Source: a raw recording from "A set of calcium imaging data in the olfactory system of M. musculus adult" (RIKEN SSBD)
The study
One recording of many. The collection uses in vivo two-photon GCaMP imaging of sensory neurons, their axon terminals in glomeruli, and mitral/tufted cells, to compare activity under different nasal airflow (natural breathing, artificial sniffing, continuous flow) and during odors at several dilutions.

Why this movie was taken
It is the acetophenone 1:100, continuous-airflow trial of a series that also has guaiacol 1:1000 and periodic-airflow trials. Odor, dilution and airflow are read from file labels; the cell type (mitral/tufted, dendrites in glomeruli) is inferred. The odor itself may be pulsed. Stimulus times are not recorded; onset near 54 s is inferred from other signals in the series. Both panels show the same 509 x 24 µm strip, 0.66 µm per pixel (enlarged 3x). Top: GCaMP fluorescence, gray. Bottom: dF/F against the 47-52 s mean, blurred 4 µm: black no change, red +30%, yellow +80%, white +150% or more, blue -25%, cyan -50%. Frames are 0.106 s apart, each the mean of 3 scans; the excerpt covers 47.0-68.8 s of 76 s. No motion or bleaching correction; detector offset not subtracted.

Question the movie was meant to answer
Does fluorescence along the strip change around the inferred odor time under continuous airflow, and if so where, when and in which direction?

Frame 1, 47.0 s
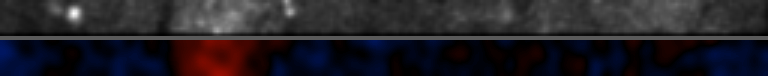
The strip crosses the glomerular layer of a living mouse's olfactory bulb. Here, axons of sensory neurons sharing one odorant receptor converge on a glomerulus and release glutamate onto the apical dendrites of mitral and tufted cells. Those cells, the probable GCaMP carriers here, admit calcium when they depolarize and fire, so fluorescence follows their activity with a lag of tenths of a second. Periglomerular and short-axon cells add inhibition within and between glomeruli, so an odor can excite some and suppress others. Breathing normally delivers odor in pulses, and airflow itself can drive sensory neurons mechanically. Steady flow should remove much of that rhythm, and the trial asks what acetophenone does without it.

Odor is not expected for about 7 s, yet the bulb is not silent. One neuropil patch roughly 60 µm wide, about glomerular size and sharply bounded by a dark gap on one side, sits about 10% above its own 47-52 s mean. Its two halves rise together, so its dendrites are probably in, or leaving, a small shared spontaneous rise, perhaps driven by airflow or network rhythm. Neighboring neuropil, including the far end in the close-up, stays within weak, patchy fluctuations of a few percent. The small compact bright spots may be somata or dendrites with high resting fluorescence; they show no comparable rise.

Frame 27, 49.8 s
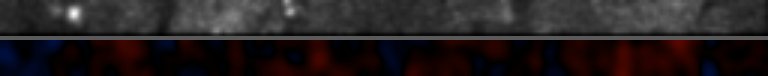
The glomerular layer keeps fluctuating before the expected odor, and two neuropil territories do so out of step. The patch that was raised at 47.0 s falls about 6% below its mean by 47.2-47.3 s, rises to about +10% around 48.0-48.2 s and again near 49.2 s, and is back near its mean at 49.8 s. The earlier "burst" is therefore better read as one of several small, brief, recurring rises. A broad patch toward the far end rises by only 6-8% near 47.5 s and 48.4 s, dips about 5% below its mean at 48.8 s, and is mildly raised now.

Because the patches peak at different moments, each glomerulus's mitral/tufted dendrites are probably following their own sensory input and local inhibition, on top of any shared drive. No steady rhythm is visible: trials of this strip with periodic airflow carry a strong 0.6 s oscillation at this stage, and this one does not, so continuous flow has removed most of the airflow pacing. Small tissue shifts could add to the fast reversals, although the compact bright spots stay put. This ongoing variability, only about 10% either way, is what an odor response must exceed or outlast.

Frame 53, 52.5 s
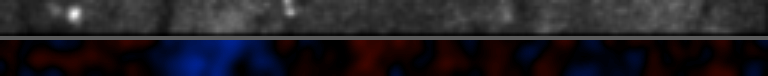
The glomerular layer is still in its spontaneous regime, and the two neuropil territories now differ in tempo as well as timing. The glomerulus-sized patch beside the dark gap makes three brief dips: to about -10% near 50.6-50.7 s, to about -12% at 51.3 s, and to about -8% by 52.5 s, regaining or slightly exceeding its mean between them. The broad far-end patch turns from mildly raised to below its mean by 50.2 s, then hovers up to 7% low for about 2 s, and is near its mean now.

When the first patch falls at 52.5 s, much of the neighboring neuropil is level or slightly raised, so a global loss of drive is unlikely. Its mitral/tufted dendrites probably pause as sensory input lapses or periglomerular inhibition arrives, letting calcium clear. Because it rebounds each time, these are lulls between small rises, not sustained suppression. Such quick drops could include local tissue movement, though the gap and compact bright spots hold position. Nothing yet resembles an odor response.

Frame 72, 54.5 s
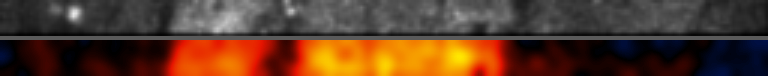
Acetophenone has probably reached the nose: a large excitation switches on in the glomerular layer between 54.4 and 54.5 s, matching the inferred onset. The glomerulus-sized patch beside the dark gap gives one more brief rise of roughly 10% at 52.8 s, lapses to or below its mean, then jumps to about 40%. The neuropil beyond it, about 140 µm long and nearly flat until now, climbs further, to about 60%. Both far exceed the roughly 10% swings before odor.

The middle stretch is wide enough for perhaps two glomeruli. Its mitral/tufted dendrites are probably depolarized together by sensory axons releasing glutamate, with calcium entering faster than it clears. Sharp edges and a weakly responding cleft between the territories point to glomerular selectivity. The far-end neuropil stays near baseline, so this is not a general arousal or brightness change, and the unmoved bright spots argue against tissue shift. Neither clear suppression nor the response's duration can be judged yet.

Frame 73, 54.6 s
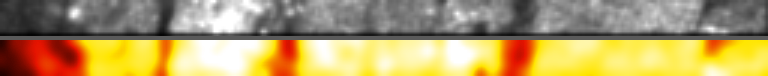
The odor-timed excitation now recruits nearly every neuropil territory in the strip, most of them within about a tenth of a second. The glomerulus-sized patch beside the dark gap and the middle stretch, already active, climb to roughly 100-150%. The far-end neuropil and the tissue across the gap jump from near baseline to about 80-110%, while the near end lags, at only 10-15%. So the last note's contrast was mostly a difference in latency.

Acetophenone at 1:100 probably activates many receptor types, with their axons depolarizing mitral/tufted dendrites within a frame or two of each other; stronger input would make some glomeruli lead. Local excitatory circuits may amplify the burst. A general arousal or breath is an unlikely cause, because in guaiacol trials of this strip the far end stays flat at odor onset while the middle stretch responds.

An artifact is possible with so abrupt a change, but a uniform light increase fits poorly: a compact bright spot gains much less than nearby neuropil, and the gaps keep their place. The gaps' smaller rises may be out-of-focus neuropil light. No suppression is visible.

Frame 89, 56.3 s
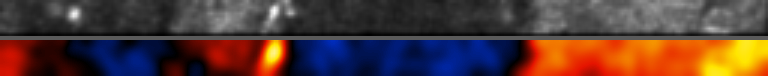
The odor-timed burst now splits into distinct glomerular responses, including the first lasting suppression. Middle-stretch dendrites fall from 100-150% at 54.6 s to about 45% at 54.9 s, cross baseline near 55.7 s and settle 5-10% below by 56.3 s, without rebounding. Far-end neuropil repeatedly re-excites, reaching 140-150% at 54.7, 55.4-55.5 and 56.0 s and dropping to 30-50% between. Tissue across the gap swings in step but ever more weakly, now touching below-baseline values. The glomerulus-sized patch rebounds with each volley too, to about 120% at 55.3 s and nearly 100% at 55.9 s, over a falling floor.

Calcium must clear and re-enter roughly every 0.6 s. No such rhythm preceded odor under this steady flow, so the odor itself is probably pulsed; breathing or network rhythm is less likely. In the middle, sensory input adapts within a second or inhibition cancels it. Because it stays low while neighbors surge, a uniform light change cannot explain this, and the earlier near-global onset hid real selectivity.

A compact bright structure at the patch's edge, probably a juxtaglomerular soma or dendrite, peaks near 54.9 s and outlasts the neuropil.

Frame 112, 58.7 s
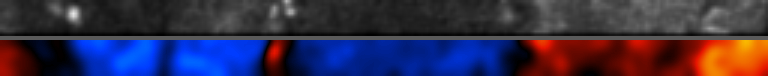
The odor-timed response has become a regular alternation of excitation and clearance, set against widening suppression. Far-end mitral/tufted dendrites reload calcium every 0.6 s, peaking near 56.6, 57.2, 57.8 and 58.3 s at about 145%, declining to 125%, while the troughs empty to roughly 30-40% and now to about 15%. The glomerulus-sized patch rebounds on the same clock but ever more weakly, from about 75% to 50, 35 and 20%; its troughs deepen to about -25%.

Middle-stretch dendrites stay low through every neighboring surge, sinking slowly from about -10 to -14%, as tonic inhibition or lost baseline input would produce. Immediately across the gap, neuropil sinks to about -25% with shrinking rebounds, so pulsed drive there weakens beneath a growing suppression.

The patch peaks with or just before the far end, and the strip's near end and the compact bright structure about 0.1 s after it, so glomeruli follow one rhythm at different latencies. The even spacing fits regular odor pulses, with sensory adaptation or inhibition shrinking the response where it fades.

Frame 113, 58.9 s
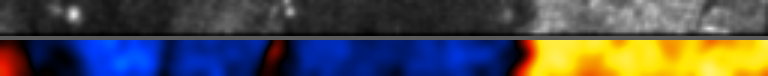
The far-end glomerular neuropil fires another odor-period burst while the middle stretch stays suppressed. Within about 0.1 s its dF/F climbs from roughly 15% to 80%, ending the trough after the 58.3 s peak. The last segment, still near 50% in the trough, rises less, so the territory becomes nearly uniform. Its mitral/tufted dendrites are probably depolarized together by a new volley of sensory input, perhaps amplified by local excitation, with calcium entering much faster than it clears.

The volley may reach other glomeruli weakly. The glomerulus-sized patch recovers from about -25% to -15%, while the near end only begins to turn up. Tissue immediately across the gap stays about 25% low, and the middle stretch remains about 15% low right up to a sharp border with the active neuropil. Those dendrites probably lack the pulsed drive or have it cancelled by inhibition. The stationary border argues against tissue shift. Meanwhile, the compact structure at the patch's edge dims; since it has lagged the far end in earlier cycles, it is probably still clearing the previous volley.

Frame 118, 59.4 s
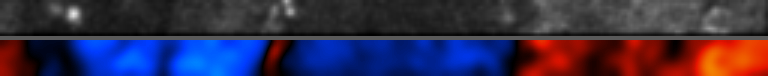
The far-end glomerulus completes another burst-and-clearance cycle, and other territories follow it in sequence. Far-end mitral/tufted dendrites peak near 59.0 s at about 115-120%, with the last segment near 140%, then drop to about 15% by 59.4 s while that segment clears more slowly, still at 40%. Near-end neuropil peaks later, at 59.1 s (about 80%), before falling to about 10%. This stagger fits a shared rhythmic drive reaching glomeruli with different latencies.

The glomerulus-sized patch rises only to about -7% at 59.0 s, then sinks to nearly -30%, as if inhibition outlasts a weak volley or the volley simply withdraws from a suppressed glomerulus. Middle-stretch dendrites stay about 15% low throughout, so their suppression remains tonic.

The compact edge structure brightens weakly at 59.2 s, about 0.2 s after the far end, so it still joins the burst, late. The far end's half-decay of roughly 0.2 s is plausible for a fast GCaMP clearing after firing stops, and the stationary borders give no need for a focus shift.

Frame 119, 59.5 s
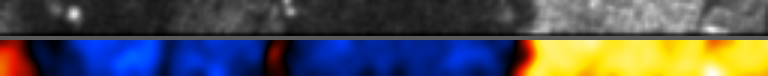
The far-end glomerulus fires again about 0.6 s after its 59.0 s peak. Within one 0.1 s step, its mitral/tufted dendrites climb from about 15% to roughly 80-110%, and the slower-clearing last segment rises from 40% to join them. The interval matches the earlier ones, so the drive keeps a steady pace of about 1.7 Hz, probably a fresh volley of sensory glutamate that depolarizes the whole dendritic territory nearly together.

Other glomeruli share it unequally. The near end begins rising, to about 25%, and the glomerulus-sized patch recovers from about -30% to -15 or -20%, so weak excitation probably reaches dendrites that stay net suppressed. Immediately across the gap, neuropil remains about 25% low, and the middle stretch stays about 15% low, consistent with tonic inhibition or lost baseline input.

Fine outlines in the last segment also change, so a small focus shift may add to the jump there, but the middle stretch's unchanged level and fixed border favor a local calcium rise.

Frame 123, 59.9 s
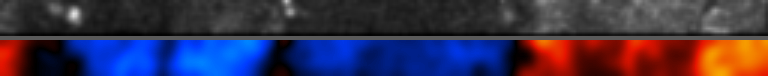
The far-end glomerulus completes another cycle of excitation and clearance, while the same rhythm leaves the glomerulus-sized patch more suppressed. Far-end mitral/tufted dendrites peak at 59.6 s at roughly 110-120%, then fall to about 20% by 59.9 s, again halving in about 0.2 s. The last segment holds near 135% through 59.7 s and is still at about 50%. Near-end neuropil again peaks about 0.1 s later, near 70%, so the stagger repeats, as expected if glomeruli have fixed latencies to a shared drive.

The patch reaches only about -11% at 59.6 s, then sinks to about -30%, among its deepest troughs so far. A weak volley may recruit periglomerular inhibition that outlasts it, though loss of baseline input would look similar. The middle stretch stays about 15% low and barely ripples, confirming tonic suppression.

The peak-to-peak interval is again 0.6 s, so the pace is holding steady while the amplitude slowly falls.

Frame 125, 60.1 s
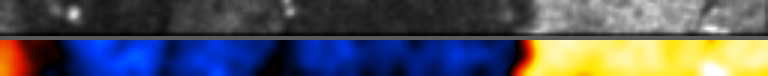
The far-end glomerulus fires its next burst, and this time the onset order is visible. Its main dendritic territory starts to reload calcium first, rising from about 10-35% to 25-50% at 60.0 s, while the last segment and the near end are still clearing. By 60.1 s the main territory reaches roughly 90-130%, the last segment joins at 100-140%, and the near end turns up to about 35%. The small start and large second step suggest a sensory volley that builds, perhaps amplified by local excitation, although a volley arriving partway through the 60.0 s frame would look similar.

The last segment's later start and slower clearance, across a thin dark line, suggest a separate dendritic group or perhaps a neighboring glomerulus.

The glomerulus-sized patch recovers from about -30% to about -17%, again sharing the drive while staying net suppressed. Neuropil immediately across the gap barely changes, and the middle stretch stays about 15% low, so its suppression still ignores the rhythm.

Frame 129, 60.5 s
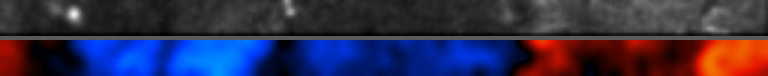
The far-end glomerulus completes its third burst-and-clearance cycle since 58.9 s, and its tenth since the odor-timed onset, emptying slightly further than before. Its main mitral/tufted dendrites hold about 110% through 60.2 s, then fall to roughly 70%, 35% and finally 10%, with some points back at baseline. Peaks near 59.0, 59.6 and 60.2 s keep the rhythm at about 1.7 Hz. Because bursts stay strong while the troughs remain low, calcium is not accumulating, so each volley probably ends in a real pause in firing.

The last segment again lags, peaking near 140% at 60.2 s and still holding 40%; the near end peaks at 60.2-60.3 s (about 70%), then drops to about 15%.

The glomerulus-sized patch sinks from about -16% to about -30% as far-end activity wanes. Inhibition outlasting each volley, as I suggested earlier, is therefore not required: rhythmic excitation withdrawing from a tonically suppressed glomerulus would look the same. The middle stretch stays about 15% low.

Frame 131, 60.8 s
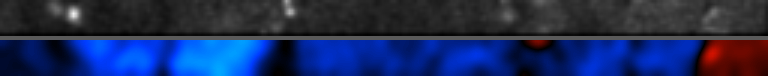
The far-end glomerulus does not fire on schedule; its mitral/tufted dendrites keep emptying of calcium and drop below their pre-odor mean. Most of that territory goes from about 10% at 60.5 s to below baseline at 60.7 s and -10 to -15% now, the first broad undershoot there since the odor-timed onset. After ten evenly spaced bursts another was due near 60.8 s, so the next volley is late, weakened or absent. Odor may be ending after about 6 s, though one missed burst cannot settle it.

The undershoot probably means that ongoing pre-odor firing has stopped too, through lingering periglomerular inhibition or lost sensory drive; bleaching is too slow to explain it. The last segment again clears late, from about 40% to 10-15%, and the near end slips from about 15% to slightly below baseline.

The glomerulus-sized patch stays near -35% and the middle stretch at about -15%, so far-end neuropil now resembles the tonically suppressed middle.

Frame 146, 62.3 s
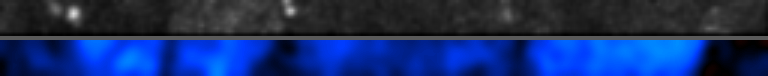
The odor-timed bursting has stopped: no territory fires a burst through 62.3 s, more than 2 s after the last far-end peak and three cycles at the earlier rate. The 60.8 s pause is therefore more than one delayed volley. Far-end mitral/tufted dendrites sink from -10 to -15% to about -25 to -30% by 61.3-61.6 s, then level off. Calcium has probably cleared to a floor set by silenced baseline firing.

The last segment falls from 10-15% to near baseline by 61.3 s and stays there, across a sharp border from its suppressed neighbor. Its separate control supports a neighboring glomerulus.

Odor offset is the likeliest end. Far-end bursts were still about 110% at the last cycle, and the guaiacol trials under the same airflow also stop pulsing after ten cycles although other glomeruli carry them; adaptation or lasting inhibition would not be expected to share that deadline. Steady airflow alone evokes no rhythm.

The glomerulus-sized patch holds -30 to -35% before easing slightly at 62.3 s, too little to call recovery. The middle stretch remains about 15% low, and compact bright spots hold steady, arguing against bleaching or focus loss.

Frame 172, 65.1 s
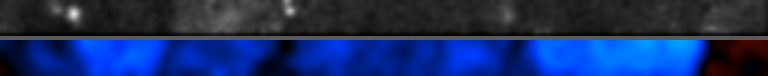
The glomerular layer begins to recover unevenly, with the glomerulus-sized patch leading. Its mitral/tufted dendrites ease from about -25% through 62.9 s to roughly -20% at 63.0-63.4 s and about -11% at 64.1 s, then stall between -10 and -16%. The small easing at 62.3 s was therefore probably the start of recovery. A climb over about 1.5 s, much slower than the bursts, suggests that inhibition lifts or tonic input returns gradually, letting baseline firing resume in part. A second acetophenone trial shows the same partial return at the same time, so it belongs to the odor's aftermath rather than to chance fluctuation.

Far-end dendrites stay at about -30 to -33%, tissue across the gap near -27%, and the middle at about -16%. The far end's persistence after the strongest bursts could reflect lasting inhibition, adapted sensory input or lingering odor. Recovery of one glomerulus while its neighbors stay low argues against a global focus or illumination change.

The near end and last segment, already near baseline, briefly reach only +3 to +6% at 64.0-64.1 s, within the pre-odor fluctuation range. No burst appears.

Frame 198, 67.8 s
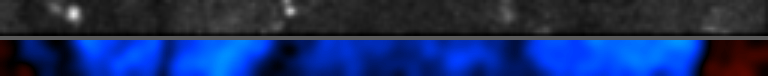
The glomerulus-sized patch loses its partial recovery. Its mitral/tufted dendrites dip briefly from about -15% at 65.1 s to -23% at 65.3 s, regain -14% by 65.6 s, then slide to about -25% by 66.6 s and -30% now, close to their post-burst floor. What I called the start of recovery was therefore a transient rebound lasting a few seconds. It rises and fades on nearly the same schedule in a second acetophenone trial, so a fixed circuit or sensory process follows the odor, not a random swing.

This descent is far slower than the roughly 0.2 s burst decays, so calcium clearance does not set its pace. Firing probably winds down gradually as tonic sensory input wanes or inhibition builds again; lingering odor could contribute. Bleaching cannot explain a rise followed by this fall, and slow focus drift is unlikely because the gap and bright spots hold while neighbors barely change.

Neuropil across the gap remains about 25% low, the middle about 15% low, and the far end 25-30% low. The near end and last segment only flicker around baseline. Suppression thus outlasts the bursts by over 7 s, with each glomerulus keeping its own level, and no burst appears.

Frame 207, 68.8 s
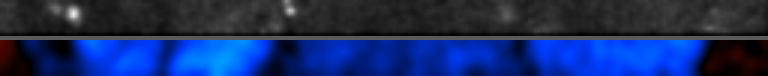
The glomerular layer stays mostly suppressed, with no burst and no full recovery through 68.8 s. Dendrites of the glomerulus-sized patch hold near -30%, tissue across the gap about -25% and the middle about -15%. The far end eases slightly, from about -30% to -26%, and a second acetophenone trial shows a similar easing. The near end and last segment only flicker around baseline.

The quiet itself is informative. Before odor, the patch's dendrites swung by about 10% within a second; now they vary by only 1-2%, so their spontaneous rises have probably stopped. Yet even their pre-odor lulls reached only about -12%, so losing those rises cannot by itself account for -30%: a steadier baseline drive must have fallen as well. In other mice, suppressed mitral/tufted calcium nearly always came with reduced sensory glutamate [PMC8059884], which favors reduced input, though inhibition is not excluded here.

Fluorescence therefore does change around the inferred odor time: nearly all neuropil rises at 54.5-54.6 s, some of it bursts every 0.6 s until about 60.3 s, and most then stays suppressed for over 8 s. Return to baseline is not reached here.

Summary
In the olfactory bulb's glomeruli, sensory axons excite mitral/tufted dendrites while local interneurons inhibit them; GCaMP reports the resulting calcium with a short lag. From 47 to 54 s, neuropil territories fluctuated out of step, by only about 10%. At 54.5 s the glomerulus-sized patch and the middle stretch rose first, and by 54.6 s most neuropil was excited, by about 80-150%; the near end followed a frame later. The territories then diverged. The middle stretch fell below baseline near 55.7 s and settled about 15% low. The far-end territory fired ten evenly spaced bursts, one every 0.6 s from 54.7 to 60.2 s, with the near end following about 0.1 s later. The patch followed the same rhythm ever more weakly and sank to about -35%. Bursting stopped after about 60.3 s, and the far end also fell, to about -30%. Apart from the patch's partial recovery around 63-66 s, most neuropil was still suppressed at 68.8 s. Probably odor drove the excitation, with lost baseline input or inhibition behind the suppression.

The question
Yes: fluorescence changes strongly at the inferred odor time, in both directions. At 47.0 s activity is local and small; at 54.6 s nearly the whole strip is raised. At 59.5 s the far-end neuropil is at 80-110% while the middle and the patch are below baseline, so the direction depends on the territory. At 60.8 s most of the strip is low, and at 68.8 s it remains so, except the near end and last segment. A second acetophenone trial repeats this sequence. In guaiacol trials the middle bursts instead and the far end does not share the onset burst, which argues for odor identity over arousal or airflow. The movie answers where, when and in which direction clearly, but the mechanism only partly. Stimulus times are unrecorded and no odor-free trial was compared. Unsubtracted detector offset means the percentages probably understate the changes.

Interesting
1. The far-end bursts keep a 0.6 s period despite continuous flow. No such rhythm precedes odor here, whereas trials with periodic airflow carry it throughout, and the guaiacol trials under continuous flow also show ten cycles. The odor itself is therefore probably pulsed at the artificial-sniff rate; I am confident of the rhythm and moderately so of its source. Test: record respiration and odor concentration, then repeat with unpulsed odor in tracheotomized mice with constant nasal flow.

2. The middle stretch is strongly excited, then turns negative within about a second and ignores its neighbors' bursts, although guaiacol drives the same stretch on every cycle. The patch, meanwhile, loses its spontaneous swings and shows a rebound that both acetophenone trials share. This could be inhibition or adapted sensory input; suppressed mitral/tufted calcium elsewhere nearly always came with reduced sensory glutamate [PMC8059884]. I am confident of the sequence, not the mechanism. Test: image sensory terminals alongside mitral/tufted dendrites, and block GABA receptors locally.

3. The last segment clears later than the adjoining far-end neuropil and returns to baseline while that neighbor stays 25-35% low, across a sharp border. Guaiacol also separates them, strongly exciting the last segment while its neighbor barely responds at onset. It is probably a separate glomerulus; confidence is fairly high. Test: map glomerular outlines anatomically and compare responses to several odors.

